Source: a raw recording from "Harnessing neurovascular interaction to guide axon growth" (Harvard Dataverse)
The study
The authors grow microvessels from human brain endothelial cells (hCMEC/D3, unlabelled) and GFP-labelled human brain vascular pericytes in collagen/hyaluronan gels inside microfluidic devices. One part of the work assesses the vessels' barrier function.

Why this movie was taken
It is one of several stage positions in a barrier assay, recorded with or without thrombin; fields from one device may overlap, and not every field need contain a lumen. 4-kDa FITC-dextran is perfused through the gel, outside the vessels. By its file name, this is a low-hyaluronan gel (exact concentration not given), grown without flow, day 5, perfused at 1 µL/min with 10 U/mL thrombin, the assay's negative control. Grey is 488 nm fluorescence, in which GFP (bright cells) and dextran (diffuse) share one channel; dye-excluding cells or lumens would look dark. Single confocal plane, 61 frames, 60 s apart, 0 to 60 min; 0.82 µm/pixel, field about 630 µm wide. Time 0 is frame 1; perfusion onset is unrecorded. Smoothed, shrunk, fixed contrast, gamma 0.7. Not registered, so gel or focus drift can move cells or take them out of plane. Brightness is not comparable between movies.

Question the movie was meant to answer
How does fluorescence inside and outside any vessel lumens change over time during dextran perfusion with thrombin?

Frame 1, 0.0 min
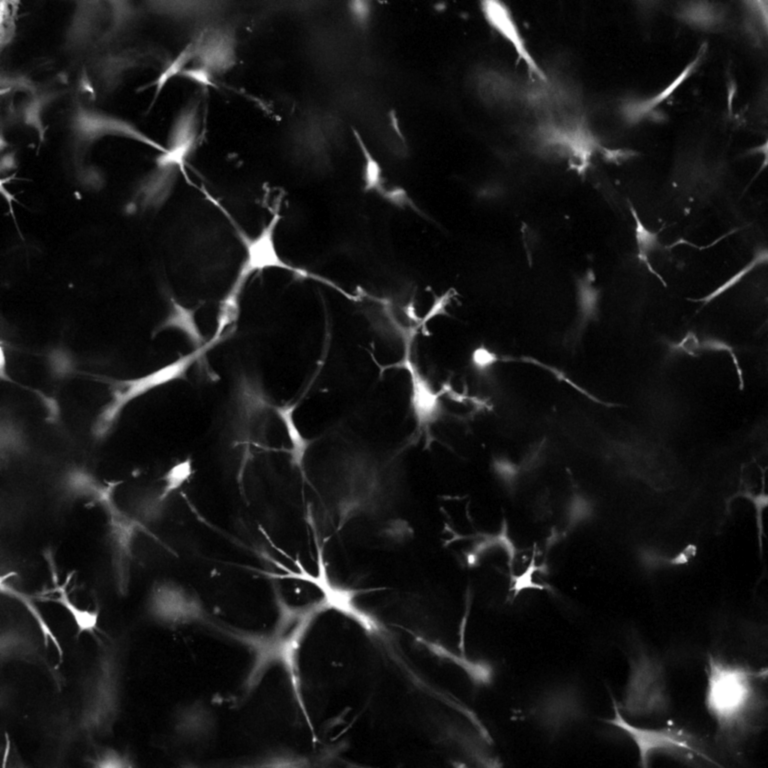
This gel holds two cell types, of which only the pericytes can be seen. Brain endothelial cells, unlabelled here, assemble into tubes whose tight and adherens junctions limit what crosses the wall; pericytes extend processes through the matrix and, in brain capillaries, wrap the endothelium and stabilise it. Dextran of 4 kDa is small enough to diffuse readily through a loose collagen/hyaluronan matrix, so perfusing it outside the vessels tests the wall from its outer side: a sealed lumen should stay dark while the gel brightens. Thrombin should weaken that seal. In other endothelia it activates PAR1, raising calcium and RhoA-driven myosin contraction, which pulls junctions apart; pericytes may also contract.

At this moment little or no dextran appears to have reached this field, since the matrix between cells is nearly black and the haze sits mostly around cells, probably out-of-focus pericytes. The GFP pericytes are spread and well anchored, with stellate or spindle bodies and long, branched processes, some reaching neighbouring cells; a few are compact or rounded. One long process arcs around a dark area, perhaps along an unlabelled vessel, but without dye outside it, a lumen cannot be told from empty gel. Barrier state is therefore still unknown.

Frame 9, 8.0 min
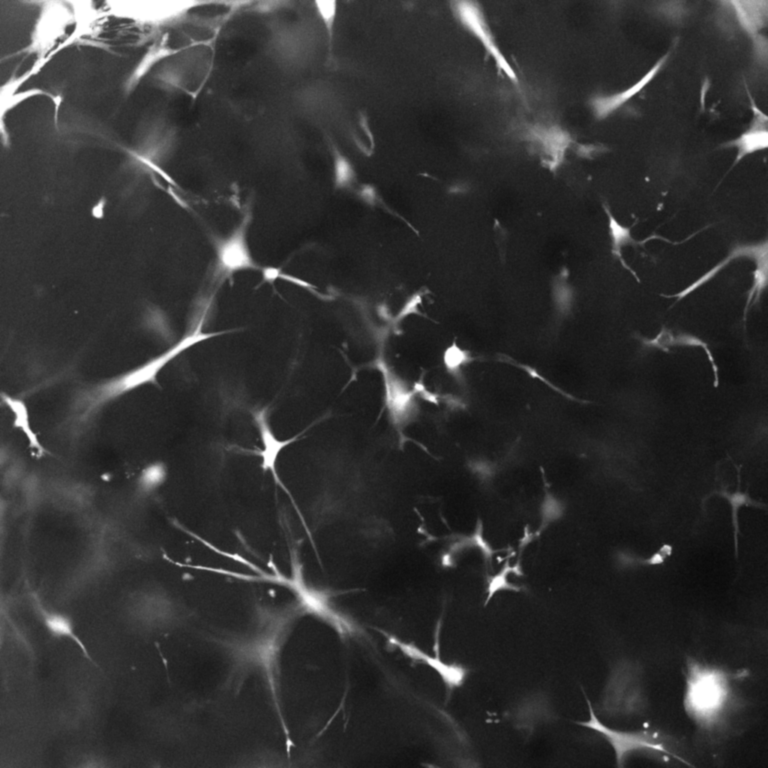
Dextran is now entering the matrix here: the spaces between pericytes stay almost black for about three minutes, then brighten to a diffuse grey by 8 minutes. The haze is about twice as strong on the left as on the right, suggesting that dye arrives from that side, though out-of-focus cells may add to it. A small dextran spreading by diffusion and slow interstitial flow through the open collagen network would do this. A few faint darker patches, tens of µm wide, begin to show between the pericytes; they may be unlabelled cells that the dye does not enter.

The region beside the arcing process brightens about as much as the matrix around it, with no sharp dye-free border. This weakens the earlier idea that it outlines a vessel, although a very leaky lumen would look similar. Barrier loss cannot be claimed without a lumen that first excluded dye.

The pericytes keep their spread, branched form, with no clear collective contraction to thrombin. All cells shift left together by about 20 µm, a little more on the left, and half of this happens in the first three minutes, before dye is visible here. A gel moving as a whole explains that better than a local response to thrombin. Some cells also swap sharpness, so focus is drifting; this probably brings the bright pericyte cluster in the upper left corner into view.

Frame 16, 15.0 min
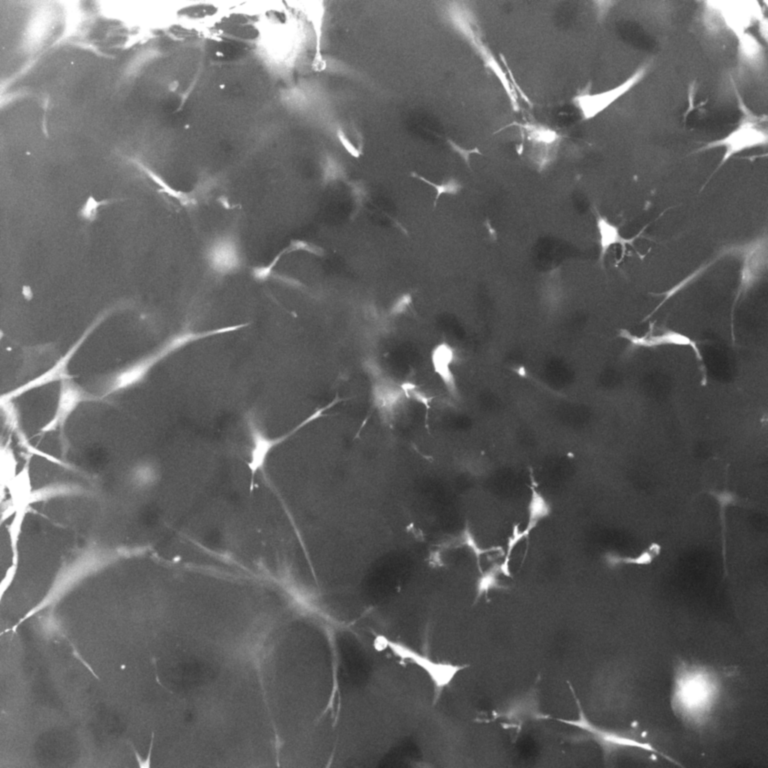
Dextran keeps loading the matrix, now at its fastest, and the rising dye reveals cells that carry no label. As the gel brightens from 8 to 15 minutes, dozens of rounded dark patches, many roughly 20 to 40 µm across, emerge between the pericytes. They occur across the field, with more of them away from the brighter left side. An intact membrane keeps dextran out, so these are probably unlabelled endothelial cells, singly or in small clusters. A few lie close together, but none forms a clear tube in this plane; a small sealed lumen or a vessel cut across would look similar. Dye exclusion here therefore shows intact cells, not yet a junctional barrier, and the patches persist with thrombin present.

The matrix stays brightest toward the left and upper left, supporting dye arrival from that side.

The pericyte network at the left edge sharpens between 10 and 12 minutes while other cells blur, too fast for growth, so a focus shift brought it into plane. Pericytes in focus throughout stay spread, without collective contraction.

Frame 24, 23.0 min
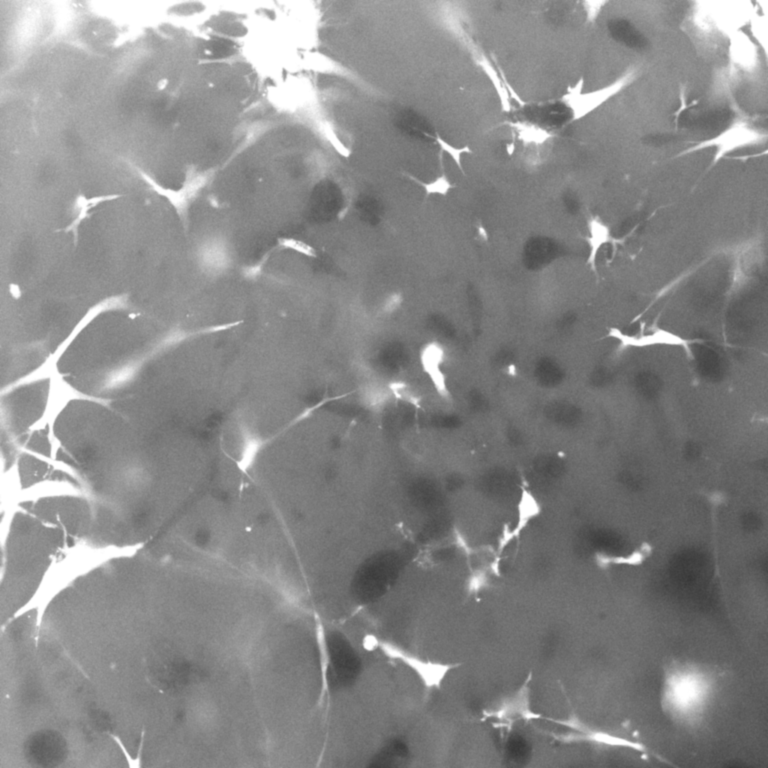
Dextran keeps filling the matrix and the unlabelled cells keep excluding it, so their outlines sharpen as the gel brightens steadily from 15 to 23 minutes. The left and upper left remain brightest, consistent with continued supply from that side. The patches turn somewhat greyer too, but stay clearly darker than the gel; out-of-focus dye above and below could explain that without entry into cells.

Some of these cells now look elongated or connected. A thin dye-free strand, roughly 90 µm long, emerges from about 16 minutes between the tip of a pericyte near the left edge and a small dark cluster. It is probably an endothelial process or narrow cord; whether it has a lumen cannot be resolved. Near the top, pericytes border a dark body, suggesting contact with endothelium. No wide lumen is evident, so thrombin's effect on junctions remains untested here.

The left-edge pericyte sharpens as others blur, indicating focus drift. The pericytes show no collective retraction.

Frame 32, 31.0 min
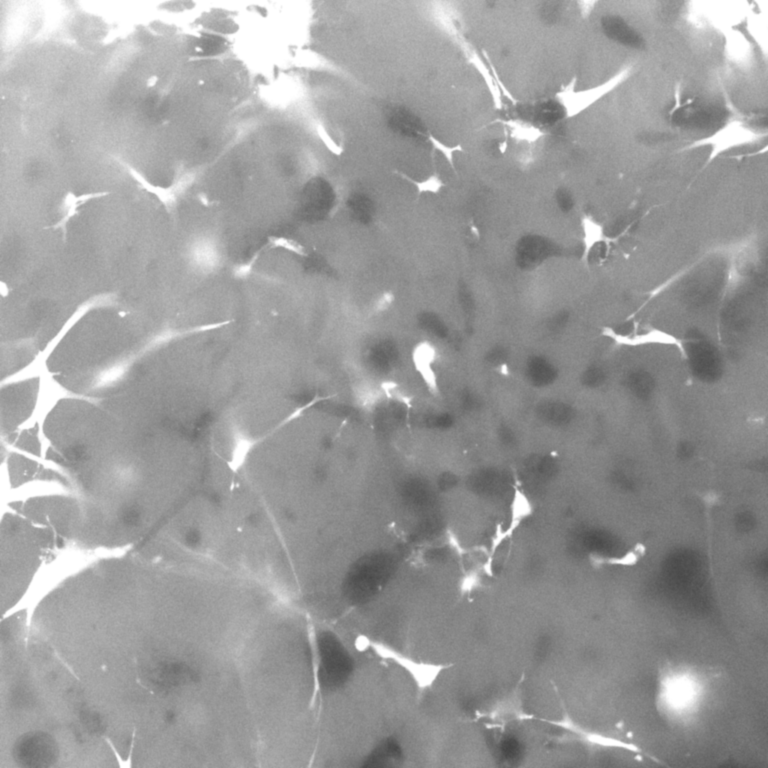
Dextran continues to load the matrix, but at little more than half the pace of the previous eight minutes, and 31 minutes into the recording the unlabelled cells still exclude it. The gel brightens across the whole field, the far right included. The left and upper left still lead by a narrowing margin, so the dye is evening out but has not yet equilibrated. The cell bodies turn greyer with the gel but keep their contrast, which fits intact membranes with dye haze above and below them.

The dye-free strand beyond the left-edge pericyte's tip now reads as part of a thin branched path: it bends at a small node, continues to the dark cluster, and a fainter line runs on past it. These are probably endothelial processes or a narrow cord. The path was already partly visible at 23 minutes, so better contrast or focus explains this more simply than growth. It does not visibly fill with dye, but without a resolvable lumen that says nothing about junctions.

Several pericytes abut dark cells, including a teardrop-shaped one whose tail points at a pericyte. The pericytes remain spread, and the small leftward shift, roughly 5 µm, is drift rather than contraction.

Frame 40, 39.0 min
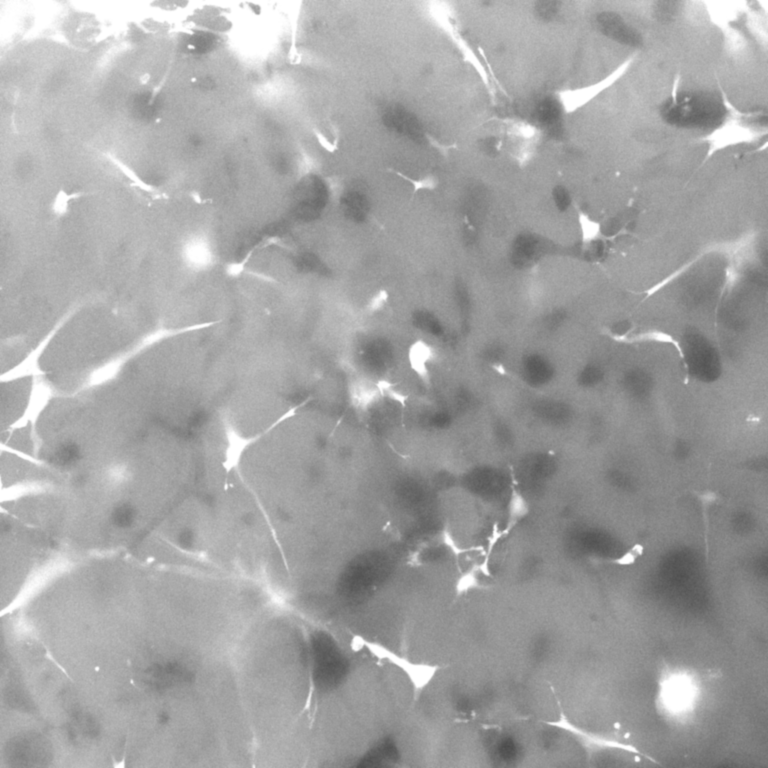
Dextran is still accumulating in the gel, but only modestly over these eight minutes, and the left side still leads, so the matrix has not equilibrated. The unlabelled cells stay clearly darker than the gel, which still fits intact membranes.

More of their shapes are now legible. The teardrop-shaped cell's tail reaches a dark body framed by fine pericyte processes, and a dark band runs from a rounded cell toward a nearby pericyte. The branched path keeps its course without lengthening or filling. These may be early endothelial cords, but no resolvable lumen exists to test thrombin's effect on junctions.

The left-edge pericyte blurs while a neighbour's long thin process sharpens, so the focal plane is changing; neither is retraction or growth. Cells move leftward by about 4 µm near the left edge but only 1 to 2 µm on the right, continuing the slight unevenness of the earlier drift: the gel is probably stretching or tilting. Pericytes do not draw inward, so there is no sign of collective contraction.

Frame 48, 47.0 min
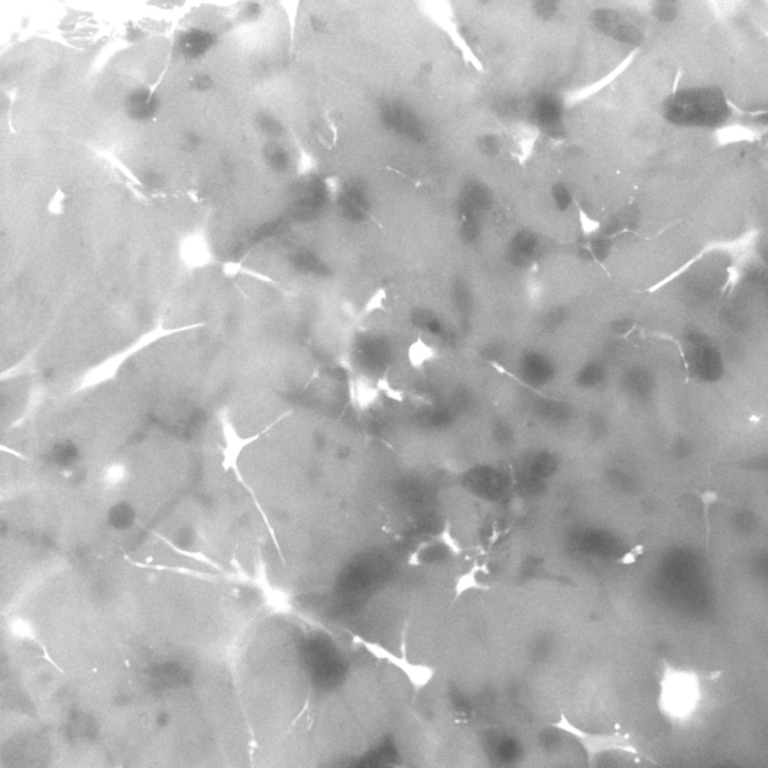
Dextran uptake picks up again: the matrix gains about twice as much from 39 to 47 minutes as in the eight minutes before, with the left still ahead. A companion field of the same condition speeds up at the same time, so the cause is probably shared, in supply or in imaging depth, rather than a change in these cells. The unlabelled cells, probably endothelial, still exclude dye. Several, including one beneath the upper-left pericyte cluster, darken or sharpen as they come into focus, which argues against widespread membrane failure.

The changing plane adds a second pericyte at the dye-free strand. The left-edge pericyte, whose tip met the strand at 23 to 31 minutes, fades from about 42 minutes, while a stellate pericyte's two beaded processes sharpen. One ends close to the same end of the strand; the other passes over or under it toward a rounded dark cell, perhaps in contact with it. Either pericyte could touch the strand, and one plane cannot decide.

The branched strand keeps its course and stays dark, but shows no resolvable lumen, so thrombin's effect on junctions remains untested. Pericytes that stay in focus keep their spread shape; others blur or appear with depth, as does a long thin process near the centre, rather than retracting or growing.

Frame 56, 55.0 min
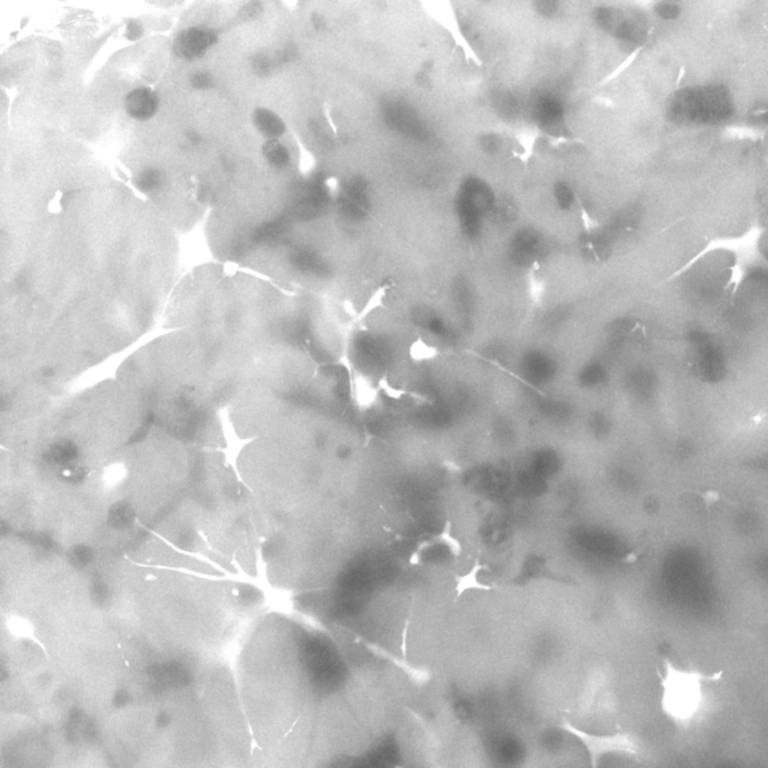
The dextran keeps accumulating, more slowly again and still strongest toward the left, while most unlabelled cells go on excluding it. Several near the top, including an adjacent pair, sharpen into smooth dark ovals, which fits intact membranes late in the thrombin exposure. At the left edge, where the GFP network has blurred away, a beaded dark cord about 100 µm long comes into focus; it is probably a row of endothelial cells joined by thin strands, with no lumen resolved.

The focal plane is returning to pericytes seen at the start. The compact upper-left pericyte again shows its stellate arms, one descending to the tip of the spindle-shaped pericyte below, and the bright rounded pericyte near the centre again bears its long thin process. Both links were present at 0 minutes, so these cells have kept their arms rather than grown new ones, and compact shape in one plane is poor evidence of rounding. Meanwhile the right-hand pericyte's process tip and the arc beside a dark cell blur away gradually without their cell bodies drawing in, arguing against contraction.

One dark upper-central cell or cluster develops a paler centre from about 53 to 54 minutes. This could be a nucleus, a vacuole or a small dye-containing lumen; because it emerged with refocusing, it cannot count as thrombin-induced leakage.

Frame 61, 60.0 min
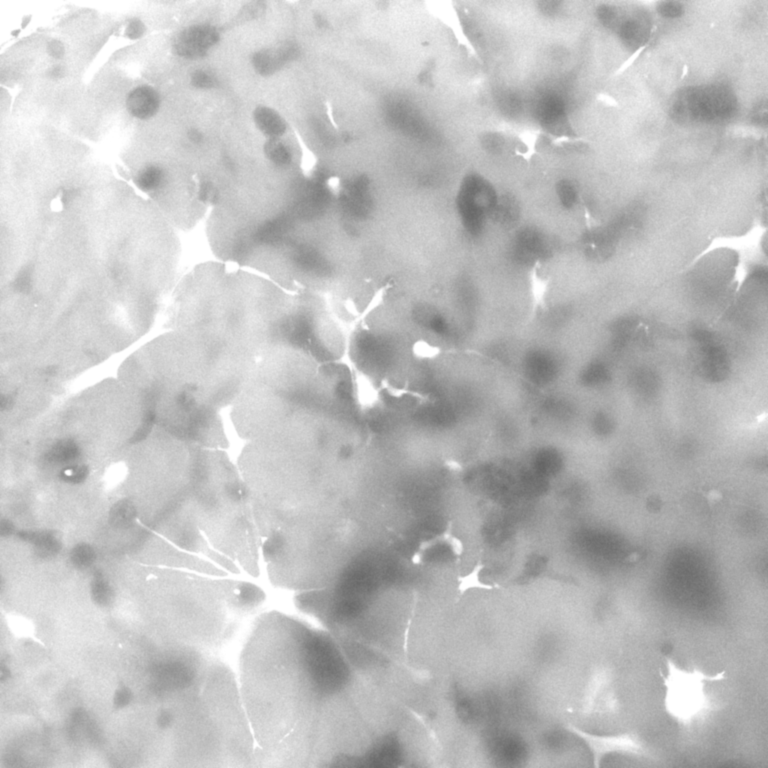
The matrix is approaching a plateau but still takes up a little dextran, and the left remains brighter. Most unlabelled cells still exclude dye at 60 minutes. Newly focused ones are also smooth and dark, so there is no sign of widespread membrane failure under thrombin.

The upper-central cell or cluster now shows a well-defined pale disc, roughly 10 to 12 µm across, inside a dark rim. The disc is brighter than the rim but clearly dimmer than the gel. A nucleus in an intact cell should exclude dextran too, so a vacuole or small lumen holding some dye is one possibility, though a gap between cells or dye seen through a thin part of the cell is also possible. In other 3D endothelial cultures, intracellular vacuoles fuse to form the luminal membrane (PMC7307772). Its filling was not seen, so it does not show junctional leakage.

The large stellate pericyte's fine process again seems to reach the spindle-shaped pericyte above it, as it did at 0 minutes, while the central pericyte's long process fades; both fit changing focus. Cell bodies do not draw inward. With no lumen shown to exclude dye first, this field leaves thrombin's barrier effect untested.

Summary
Pericytes, marked by GFP, form a branched network in a gel shared with unlabelled, probably endothelial, cells. Dextran perfused through this gel probes what those cells exclude. The matrix stays nearly black for about three minutes, is diffuse grey by 8 minutes, then fills fastest between about 8 and 23 minutes. Gains shrink to 39 minutes, rise again from 39 to 47, and fade toward a plateau at 60. The left leads throughout, by about twofold at 8 minutes but only 1.3-fold by 47, suggesting supply from that side. From about 8 to 15 minutes, rising dye reveals dark, dye-excluding cells, some elongated or joined in thin strands. Most cells followed keep a nearly constant fraction of the local gel brightness to the end, which fits intact membranes.

The focal plane moves away and then partly returns: several pericytes seen at 0 minutes are back by 55 to 60 with the same arms and links. Their spacing is kept or slightly wider sideways, although all have shifted left. This is the best evidence here against collective pericyte contraction within the field, although small, local or off-field contractions could be missed.

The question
The movie answers this partly: it shows the outside, but not the inside of a vessel. Outside, fluorescence rises from near black (0 minutes) through clear grey (15 and 31) to pale grey (47 and 60), unevenly, with gains that slow, briefly recover at 39 to 47 minutes, and slow again. A companion thrombin field recovers at the same time, so supply or imaging depth is likelier than cell behaviour. Contrast is non-linear and the plane moves, so these are not rates. Inside, no lumen can be followed. Dark bodies at 8 to 60 minutes are probably cells, and their greying tracks the gel, as out-of-focus dye would. The pale disc at 60 minutes might be a small lumen, but its filling was not seen. Untreated fields of the dataset also hold dye-excluding cells, and one shows a dark-walled, tube-like profile; no comparable tube is seen here. Thrombin's effect on junctions is therefore untested.

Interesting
1. One dark upper-central cell or cluster contains a pale disc about 10 to 12 µm wide (visible from about 53 minutes, clear at 60), brighter than its rim but dimmer than the gel. It could be a vacuole or early lumen holding some dye; a gap between cells is possible. Confidence is low to moderate. Test with z-stacks, membrane and VE-cadherin labels, and bleaching the disc to see whether dye returns.

2. Pericytes abut dark cells repeatedly, and the large stellate pericyte curves beside one at 60 minutes. This may be early recruitment to endothelium. Proximity is fairly clear, but contact and cell identity are uncertain. Test with CD31 and basement-membrane staining in 3D, and compare contacts with randomised positions.

3. Recognisable pericytes shift left by roughly 35 to 55 µm between 0 and 60 minutes, more on the left, so spacing widens by about 2 to 4% sideways. About half the shift is over by 8 minutes, and it starts before dye is visible, so a local thrombin response is unlikely to have started it. A companion thrombin field also slides left by about 20 to 30 µm before partly reversing, while gels in two untreated fields, from other devices, move 2 µm or less apart from one abrupt view change. Perfusion may stretch or swell this soft gel, or cells elsewhere may pull on it. The shift is clear, but its cause is uncertain, since tilt or stage drift could contribute. Test with embedded beads, z-stacks and varied flow without thrombin.

